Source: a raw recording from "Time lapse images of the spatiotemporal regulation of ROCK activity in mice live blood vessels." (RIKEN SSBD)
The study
Subcutaneous arterioles of living transgenic mice are imaged by two-photon microscopy before and after focal laser ablation, used as a model of vasospasm. Mice carry FRET biosensors for ROCK, ERK or PKA, or a calcium sensor in smooth muscle; some receive drugs or PBS.

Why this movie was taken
It is one of several control-group recordings with the ROCK sensor, for comparison with treated mice. Top: total sensor fluorescence (grey; structure, not activity). Bottom: FRET/CFP ratio relative to its baseline median, blue 0.8 through green 1.05 to red 1.3 (higher = more ROCK activity), dimmed where signal is weak, grey where a detector saturated. Channel identities are inferred. One optical plane, 145 x 36 µm, 37 frames 5.01 s apart, 0 to 180 s. Frames 1-10 are baseline; 11-12 are black (no images). Ablation presumably fell in this pause; imaging resumes at frame 13 (60 s). The saved target spot is 54% across, 19% down the field. The sensor is not specific to smooth muscle, and the ratio is unreliable in burned tissue and flowing blood. Offset subtracted and smoothed; motion and focus are uncorrected, and focus changes can shift the ratio by several percent. Oblique streaks in the lumen are probably moving blood cells.

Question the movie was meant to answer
Do ROCK activity and the shape of the vessel change after focal laser ablation and, if so, where and when?

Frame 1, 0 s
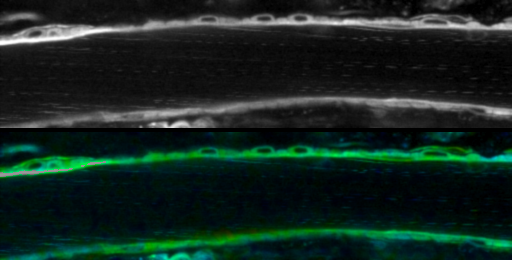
This is a living arteriole cut lengthwise: two walls of endothelium wrapped by circumferential smooth muscle, with an open lumen between them. Smooth muscle sets the diameter. Calcium activates myosin light-chain kinase, while RhoA-activated ROCK restrains myosin phosphatase, so myosin stays phosphorylated and tone persists even when calcium falls. Focal laser injury will test whether ROCK rises in the wall, whether the rise stays at the wound or spreads, and whether narrowing accompanies it.

For now the vessel is open and perfused. Its lumen is roughly 20-23 µm wide with no tight local constriction, although the wall opposite the saved target already bows inward by about 4 µm relative to its flanks. Fine streaks running along the lumen fit blood cells moving during the scan. The FRET/CFP ratio sits near baseline along both walls, with only mild patchiness, so no focal ROCK activation is evident. That is a relative reading and does not mean ROCK is inactive, since resting arterioles usually hold some tone.

Dark ovals bordered by sensor on the outer side of one wall are probably nuclei that exclude the sensor, in smooth muscle or adventitial cells; expression alone cannot tell which. The saved target lies in this wall, between two of them. Farther along, the saturated luminal edge beside a cell cluster gives no usable ratio.

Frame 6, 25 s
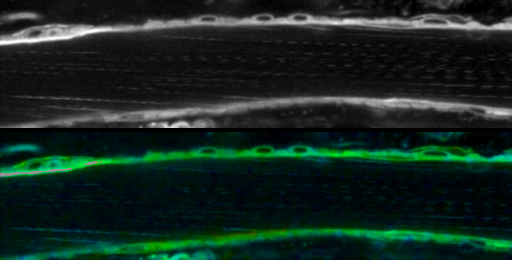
The arteriole is holding a steady diameter: over 25 s neither wall moves inward or outward, and the nuclei on either side of the future target keep their shape and spacing. Smooth muscle force is therefore balancing blood pressure, with no spontaneous vasomotion on this short timescale. Probably myosin phosphorylation is in steady state, with kinase and phosphatase activity matched.

ROCK activity shows no sustained change either. The ratio stays near baseline along both walls. A slightly higher patch on the wall opposite the target fades and returns between frames, so it fits measurement noise or small focus shifts better than a ROCK pulse.

Blood keeps flowing, since the luminal streaks are rearranged in every frame. They are brighter than the surrounding blood, so they may be sensor-carrying platelets or leukocytes rather than red cells. More of them at 25 s need not mean faster flow, because their number depends on which cells cross the plane during the scan.

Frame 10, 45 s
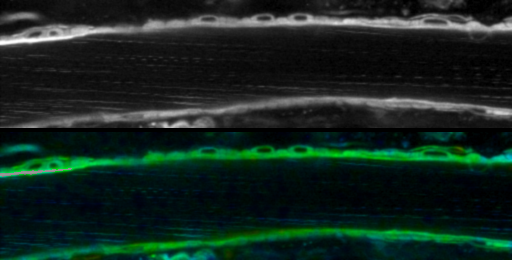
The arteriole remains in its resting state through the last image before the pause. Both walls keep their position to within small frame-to-frame shifts, so the lumen stays about 20 µm wide and smooth muscle tone still balances pressure. The nuclei flanking the target are undisturbed, and changing streaks show that blood is still flowing.

ROCK activity has no directional trend. The raised patch on the wall opposite the target weakens, returns faintly around 40 s and weakens again, supporting the earlier reading of noise or focus. After injury, a credible ROCK response would have to exceed this flicker, persist over several frames and occur in intact wall beyond the burn.

Far from the target, a faint rounded outline about 6 µm across projects into the lumen from the same wall. It stays in place while the blood streaks change, so it is probably a leukocyte resting on the endothelium or a bulging endothelial cell. Its varying clarity fits slight focus drift better than a cell arriving or leaving.

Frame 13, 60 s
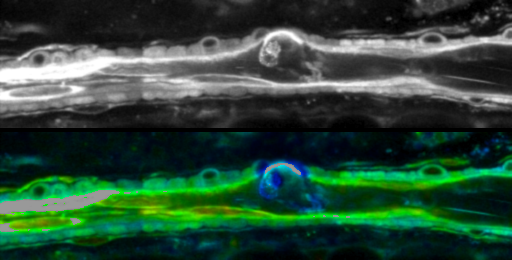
The arteriole has constricted hard within the unseen 15 s. Both walls have moved inward: the outer diameter has fallen from about 25-27 µm to 15 µm, cutting the lumen from 20-23 µm to roughly 3-8 µm on either side of the target, with less narrowing at the far end. Smooth muscle is probably contracting: its cells now stand out as a row of plump profiles, as expected when circumferential cells shorten and thicken. The endothelium, probably the bright inner layer, is crowded inward.

The injured wall instead bulges outward relative to its contracted neighbours as a thin arc, likely because its damaged muscle cannot resist pressure. Granular material in the lumen there could be cell debris or an early platelet clump. The low ratio at the burn is not evidence of ROCK inhibition.

In intact wall, the ratio has risen by about 5-10% in the inner layer, while the muscle profiles stay near or slightly below baseline. Early contraction may therefore be calcium-driven, and the inner rise may be endothelial, though tissue shift and refocusing could alter the ratio. Blood streaks are now sparse, so flow is probably reduced.

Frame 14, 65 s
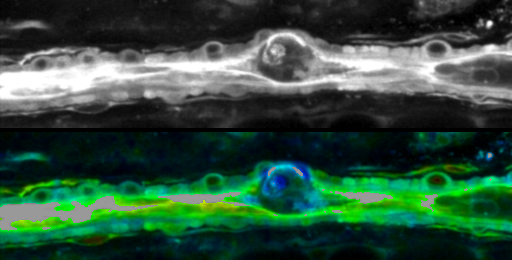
The arteriole is still clamping down: on both sides of the injury the two inner layers now nearly meet, leaving only thin slits of lumen in this plane. The injured segment stays open as a rounded chamber roughly 14 µm across, holding the granular material. This contrast fits intact muscle contracting while the burned muscle cannot. Probably the contraction is folding and packing the endothelium inward, though a slightly off-centre cut could exaggerate closure.

The wall nuclei on either side have moved inward with the muscle row and become rounder. That supports their being smooth muscle nuclei, compacted as their cells shorten and thicken.

Blood flow has probably slowed greatly or stopped. Beyond the constriction, rounded cell outlines replace the streaks in the still-open lumen.

ROCK activity does not clearly rise with the tightening. A few muscle profiles edge up, but most stay near baseline, and crowded endothelium saturates the detector, hiding its ratio. Contraction still appears to lead any muscle ROCK signal.

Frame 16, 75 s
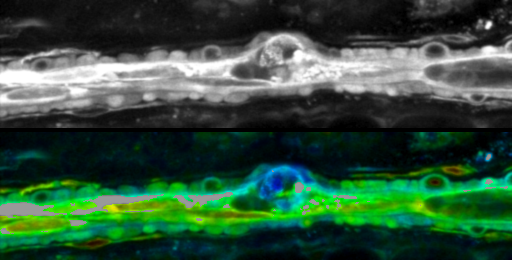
The injured segment is now being plugged from inside. A bright mass appeared at one shoulder of the chamber at 70 s, and by 75 s it has become a field of grains about 1-2 µm across, extending into the adjoining constricted lumen. Their size and rapid build-up fit platelets captured by damaged endothelium and exposed collagen, favouring an early thrombus over debris alone, though no platelet marker confirms this. The open space is reduced to a small pocket on the other side, and the burned wall still bulges.

The constriction holds rather than deepening much. Intact muscle cells on both sides stay plump, while the far lumen remains open.

Many muscle profiles have drifted from slightly below to about baseline or just above, possibly the start of a ROCK rise, but still within the range of focus effects. The highest ratios lie in dimmer spindle-shaped areas of the inner layer, probably endothelial nuclei or slits of lumen, making them weak evidence for endothelial ROCK activation.

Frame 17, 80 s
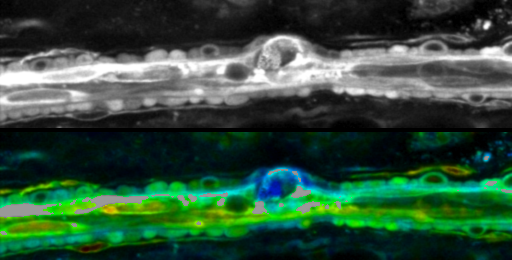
The lumen on the open side of the injury has reappeared closer to the wound: a slit about 5-6 µm wide now reaches some 20 µm further along the segment that looked closed at 75 s. The muscle rows there stay plump and have moved outward by only about 0.5 µm near the wound and 1.5 µm farther along, so this is not clear relaxation. Blood pressure may be parting the folded endothelium, but a small plane shift could also expose a lumen that never fully closed, and the nearby wall nucleus, now flatter, supports that. The earlier impression of closure was probably overstated.

Across the wound, the constriction has probably begun to yield: the muscle row opposite the burned side has moved outward by about 1.5 µm while the folded endothelium still fills most of the lumen.

Bright material, probably aggregating platelets, now fills the gap between the burned chamber and the remaining pocket, which has become a rounded space about 7 µm across. The grains on the other side form a narrower band, fitting a plug still rearranging.

ROCK shows no uniform rise. Muscle opposite the burn on the open side reads about 3-4% above its resting value, a possible delayed increase, while the inner layer on the burned side there drops to slightly below baseline, suggesting the earlier high ratio there partly reflected tissue position.

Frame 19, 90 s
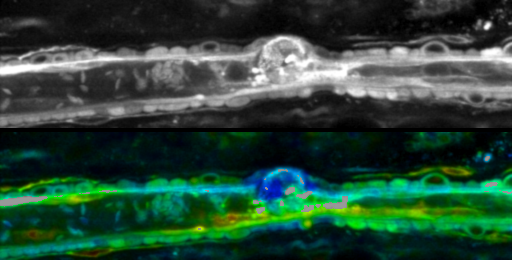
The arteriole has reopened on one side of the injury. Between 85 and 90 s the folded endothelium there was swept back against the walls, leaving a continuous lumen about 10 µm wide up to the plug. The muscle is yielding more gradually: the row opposite the burned side has moved outward about 2 µm since 80 s and the other row about 1 µm, continuing a widening already under way. Pressure therefore probably unfolded the endothelium over muscle that had started to give but remained strongly contracted. The other side remains narrow.

Blood apparently surged in, leaving long streaks at 85 s, then slowed: by 90 s cells appear as short, separate profiles, consistent with flow stalling against the plug. A grainy clump about 9 µm across, some 30 µm from the wound, may be a platelet aggregate. Bright material has also filled the chamber's remaining gap, so the plug is consolidating.

ROCK readings in muscle stay within a few percent of baseline during reopening. The inner-layer ratio has dropped to baseline where the endothelium was swept back, yet stays about 10% high along the wall opposite the burn near the wound. Part of the earlier rise may thus be crowding or tissue position, but an inner-layer ROCK increase remains possible.

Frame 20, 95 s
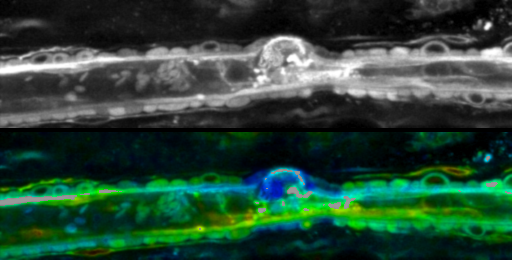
The reopened segment has become a nearly stagnant pocket, held open by pressure but blocked by the plug. The lumen stays about 10 µm wide and neither muscle row moves detectably, so the recovery has paused with the intact muscle still contracted. Blood cells appear as compact, separate profiles in new positions, which fits slow drifting or eddying rather than through-flow.

The grainy clump has shifted only about 1 µm toward the wound and now has a lobe on its lower side. Its packed, small subunits and persistence in slow blood favour a platelet aggregate gaining cells, although rotation through the plane could expose the lobe. The plug at the wound keeps its overall shape, while its bright grains rearrange, so it has not broken up.

Several muscle profiles on the burned side of the reopened segment edge above baseline, while the adjacent inner layer falls further below it. These opposite shifts are small, so a muscle ROCK rise remains only possible until it persists.

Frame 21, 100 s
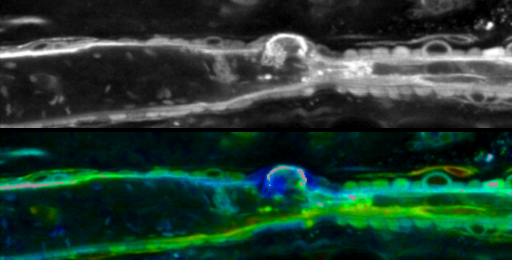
The arteriole is now widening quickly on the reopened side, and the muscle itself is clearly lengthening. In 5 s both walls moved outward and the lumen went from about 10-12 to 17 µm, against roughly 23 µm at rest. The muscle profiles thinned and the rounded wall nuclei there flattened, reversing the earlier compaction. Probably tone is falling while blood pressure stretches the wall. The pause at 95 s was therefore brief. Across the wound, muscle stays plump and the lumen narrow, so recovery is one-sided.

The widening extends to the burned chamber, absorbing the rounded pocket and thinning the grains at its mouth. Bright material remains packed in the neck beyond, where the plug probably still obstructs flow; short, scattered cell profiles fit slow blood. The large clump is gone from its place, and a smaller, fainter patch lies nearer the wound, possibly a remnant carried there.

The two walls now read differently. On the burned side the widening wall has dropped to roughly 3-5% below its resting ratio, most strongly toward the wound, while near the wound the wall opposite stays 3-4% above. The drop fits a ROCK decline as tone falls, but thinning and focus could contribute. The high ratio along the inner layer opposite the burned side eases as it thins without returning to baseline.

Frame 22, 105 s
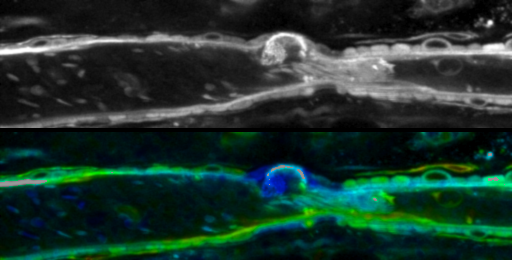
The arteriole is now reopening on the second side of the wound, so recovery is no longer one-sided. Within 5 s the folded endothelium and the slit between its folds were drawn back against the walls, leaving a single lumen about 9-10 µm wide. The muscle has yielded too: both walls moved outward by 1-2 µm and the wall nuclei flattened, yet many muscle profiles remain plump. Pressure probably unfolds the endothelium while partial loss of tone accompanies it. A thin-rimmed cell about 7 µm across, possibly a leukocyte, stands clear in this lumen; a similar outline was already held in the slit from 80 s, so it was probably retained there rather than newly arrived.

The neck is still blocked. The plug is now a streaky mass running obliquely from the burned chamber, ending in a rounded head in the newly opened lumen. The streaks could be stretched aggregate or residual endothelial folds.

Muscle ROCK readings decline modestly around this reopening. Muscle opposite the burn, about 3-4% above rest at 80 s, is back at its resting value, and the burned side reads about 4-5% below. The inner-layer ratio eases but stays raised along the opposite wall near the wound. A small ROCK fall may therefore accompany relaxation, although changes of this size could also come from thinning and focus.

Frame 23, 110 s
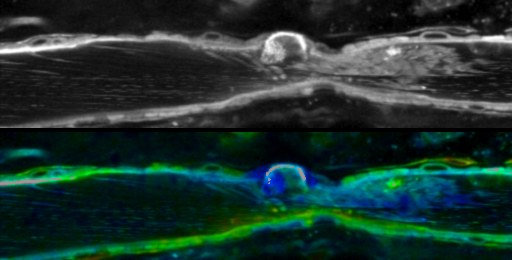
Blood is flowing through the injured neck again, and the arteriole beyond it is refilling. A dark channel a few micrometres wide has opened between the plug and the opposite wall. Fine streaks replace the compact cell profiles, converging on the neck from the first-reopened side and continuing beyond it.

The plug's head has spread about 20 µm away from the wound into a frayed mass with trailing strands, as expected of a loose platelet aggregate pulled downstream. Flow therefore probably runs from the first-reopened side to the second, which would explain why upstream pressure opened that side first. The thin-rimmed cell has left mid-lumen, washed away or pushed aside: a faint rounded body now sits on the burned-side wall about where one rested before injury.

The downstream lumen has widened from about 10 to 16 µm while muscle profiles and wall nuclei flattened, so the muscle is lengthening under restored pressure. The wall opposite the burn now protrudes about 8-9 µm relative to its flanks, twice its resting bow, because the flanks have widened more than the wound.

Muscle on the burned side reads about 4-7% low on both flanks, possibly a ROCK decline but within focus effects. The luminal face of the opposite wall remains about 5% above rest. The plug's low ratio is unreliable in moving material.

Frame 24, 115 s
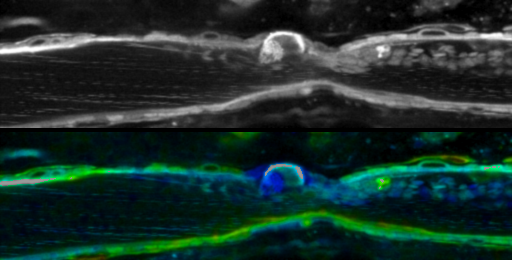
Restored flow is breaking up the plug's downstream part. The frayed mass beyond the neck has become a row of separate rounded clumps, each about 4-5 µm across, stretching some 40 µm along the burned-side wall. They are probably platelet aggregates shed from the plug, although leukocytes cannot be excluded. Compact clumps lie beside finely streaked blood, suggesting slow flow sheltered behind the plug and faster flow along the opposite wall. A bright knot near the neck has shifted only a few micrometres toward the wound, so it is probably tethered or held in an eddy.

The remaining plug still narrows the neck, but the channel past it is clearer, and the oblique strands on the upstream side have mostly gone.

The muscle is now easing slowly: both open segments widen by about 1 µm, while the wall opposite the burn still protrudes, perhaps from residual local contraction on top of its resting bow. ROCK readings keep their new pattern: the burned-side wall stays about 5% low on both flanks, while the luminal face of the protruding wall stays about 5% high, a lasting local difference carried over from the spasm. Readings in the clumps and saturated knot are unreliable.

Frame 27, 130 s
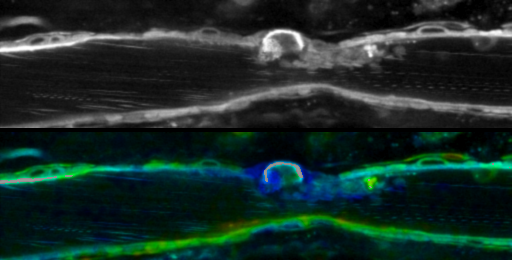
The plug is now shedding material in bursts while the muscle relaxes only slowly. The clumps seen at 115 s had mostly washed out of the downstream segment by 120 s, a fresh train with drawn-out tails reached it at 125 s, and by 130 s it had largely cleared again. Repeated loss suggests weakly bound platelets building up on the plug and then being torn off by flow. Rows of fine dashes in the cleared lumen fit fast-moving blood cells caught on successive scan lines.

What remains is a denser band along the burned-side wall, leaving a channel about 5 µm wide. Its bright knot creeps about 3 µm toward the wound, against the inferred flow, and slows as it goes. That supports tethering, with plug contraction or an eddy pulling it back.

Both open segments widen by about 0.5-1.5 µm over 15 s, and the opposite wall still protrudes. The raised ratio on that protrusion's luminal face persists at about 4-7% above its resting value. It has been present since the spasm, so it is better read as a slowly fading remnant of the early inner-layer rise than as a new, late ROCK rise. Endothelium could carry it, since ROCK also drives endothelial contractility (PMC12650322), but one optical plane cannot assign the layer.

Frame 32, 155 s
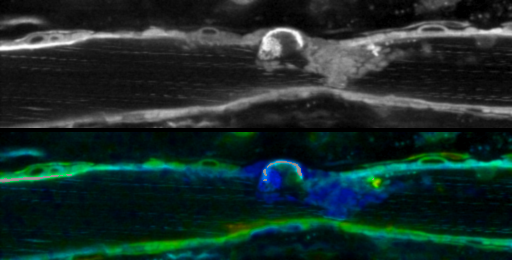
The plug has abruptly grown across the injured neck. For about 20 s it stayed a band of packed grains along the burned-side wall, with its edge shifting and a channel left open. Between 150 and 155 s a dense lobe projected from it, reaching or nearly reaching the opposite protruding wall in this plane. New platelets probably joined, and a few elongated clumps passing along the upstream wall at 150 s may have been supply. Part of the old plug was also dragged: a gap opened beside the burned chamber, and the bright knot, steady until then, moved 1-2 µm downstream. Fine dashes persist on both sides, so blood probably still passes around the lobe above or below this plane.

The muscle shows no new constriction, so this narrowing is thrombotic; the injured segment has in fact widened by about 1 µm since 130 s, mostly as the opposite wall draws back. The raised ratio on the upstream flank of that wall is easing with it, now about 2-3% above rest instead of 4-5%. The two together fit slow local relaxation, but the signal lies in a dim luminal edge beside below-baseline wall, so an edge or focus artefact remains possible.

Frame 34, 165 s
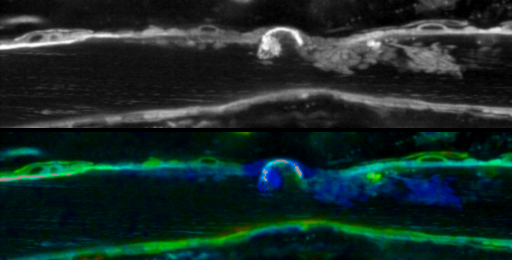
The fresh thrombus has failed to hold, and flow is pulling its unstable lobe downstream. At 160 s the lobe had begun to lean away from the wound and a narrow gap separated it from the opposite wall. By 165 s a frayed mass about 18 µm long lay beyond the bright knot, probably largely the displaced lobe. A thin strand still seems to link the mass to the knot, which stays in place, so it is probably stretched and tethered rather than fully shed. Weak platelet contacts are likely yielding to shear while a firmer core holds at the damaged wall.

The channel is again roughly 5 µm wide, and material beneath the burned chamber has cleared. The opposite wall recedes by less than 1 µm, so reopening comes from plug movement, not dilation.

The ratio on the protrusion's upstream flank stays slightly raised. Its crest reads higher than at 155-160 s, but it has been flickering by this much and was higher still at 115-135 s, so this frame does not show ROCK activation spreading toward the crest.

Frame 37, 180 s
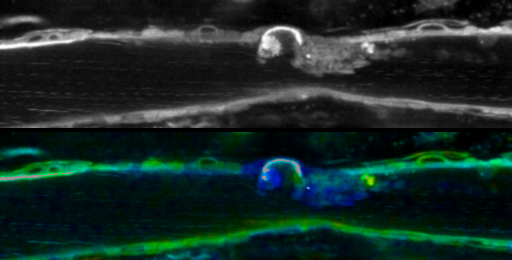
The thrombus has shed its loose downstream mass, leaving a compact core on the injured wall. The frayed mass was gone by 170 s, with only small elongated fragments beyond the knot, so its strand probably gave way under shear. By 175 s a new lobe projected into the channel, and by 180 s the plug had filled out around it toward the knot, with a short tail trailing downstream; a bright grain in it stayed put, so it grew more than it was swept away. Platelets are probably still joining and being reshaped by flow. The knot crept about 1 µm toward the wound, as if recoiling once the drag was released.

The channel stays about 4-5 µm wide, and fine dashes on both sides fit continuing blood flow. Muscle changes diameter by well under 1 µm in this interval. The opposite wall still protrudes about 6-7 µm, against 9 µm at 120 s and 4 µm at rest, so it has been relaxing slowly.

The raised ratio on that protrusion has faded close to baseline along with this slow retreat, which suits a local ROCK signal declining with tone but does not prove one. Over these two minutes the arteriole constricted and largely reopened. Muscle ratios never rose by more than about 5%, and the burned-side wall ended about 3-5% low; the remaining narrowing comes from thrombus plus the protruding wall.

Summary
Smooth muscle sets this arteriole's diameter against blood pressure, and ROCK can prolong contraction by restraining myosin phosphatase. From 0 to 45 s the resting wall held a lumen of about 20-23 µm with flowing blood. By 60 s, after the unseen pause, intact muscle had contracted into plump profiles and the endothelium was probably folded inward. At 65-75 s the outer diameter had halved, from 25-27 to about 13 µm, leaving only slits of lumen on either side, while the burned wall bulged. From 70 s granular material, probably platelets, plugged the injury. One side began to widen by 80 s and reopened at 85-100 s, the other at 105-110 s. Pressure probably unfolded the endothelium while the muscle lengthened and flattened. Flow through the neck returned by 110 s. The plug then repeatedly shed and regrew, nearly spanning the channel at 155 s and leaving a 4-5 µm channel at 180 s. The wall opposite the burn stayed inward but receded slowly. Muscle ROCK readings shifted by only a few percent: up to about 5% above rest opposite the burn around 75-95 s, then about 3-7% below rest on the burned side from about 100 s onward.

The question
Partly. Shape changes clearly: strong constriction on both sides of the wound at 60-80 s, recovery mainly at 80-110 s with slow widening afterwards (to about 25 µm outer diameter upstream and 21 µm beside the wound downstream by 180 s), and lasting narrowing at the wound from thrombus plus the protruding opposite wall. ROCK gives a weaker answer. The ratio rose about 10% in the crowded inner layer at 60-95 s. It fell as the folds opened on the burned side, but on the luminal face opposite the wound it persisted and eased toward baseline only by about 145-180 s. Muscle lagged: it was near or slightly below baseline when already contracted, then edged up 3-5% in places and came down around relaxation. Another control recording also shows a raised inner layer in spasm and a raised luminal edge opposite the wound after reopening, so the pattern is not unique to this vessel. These small shifts remain within possible focus effects, 15 s are missing, saturation hides some tissue, and the plane moved.

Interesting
1. The plug kept a core at the injured wall while its downstream part was repeatedly shed and replaced. This could be a stable core with a loosely bound platelet shell, as described for laser-injured cremaster arterioles (PMC13004377). Shedding and regrowth are fairly certain, platelet identity only probable. Platelet and P-selectin labels, with and without a P2Y12 blocker, would test it.

2. The side inferred to be upstream reopened first, while the plug still blocked the neck. Muscle there began to widen slowly before the endothelium was swept back, then lengthened fastest at 95-100 s. Pressure trapped behind the plug may help end the spasm, but falling tone could come first. Volume imaging with flow and calcium measurements, varying upstream pressure, would test it.

3. The wall opposite the burn bowed inward about 4 µm at rest, protruded 9 µm at 120 s and still 6-7 µm at 180 s, and its raised luminal ratio faded over the same period. This could be residual local contraction with ROCK activity, perhaps driven by platelet thromboxane or serotonin, or mechanical distortion and an edge artefact. Persistence is clear, cause uncertain. Calcium imaging there, plus a ROCK inhibitor, a vasodilator or a thromboxane receptor blocker, could separate these.

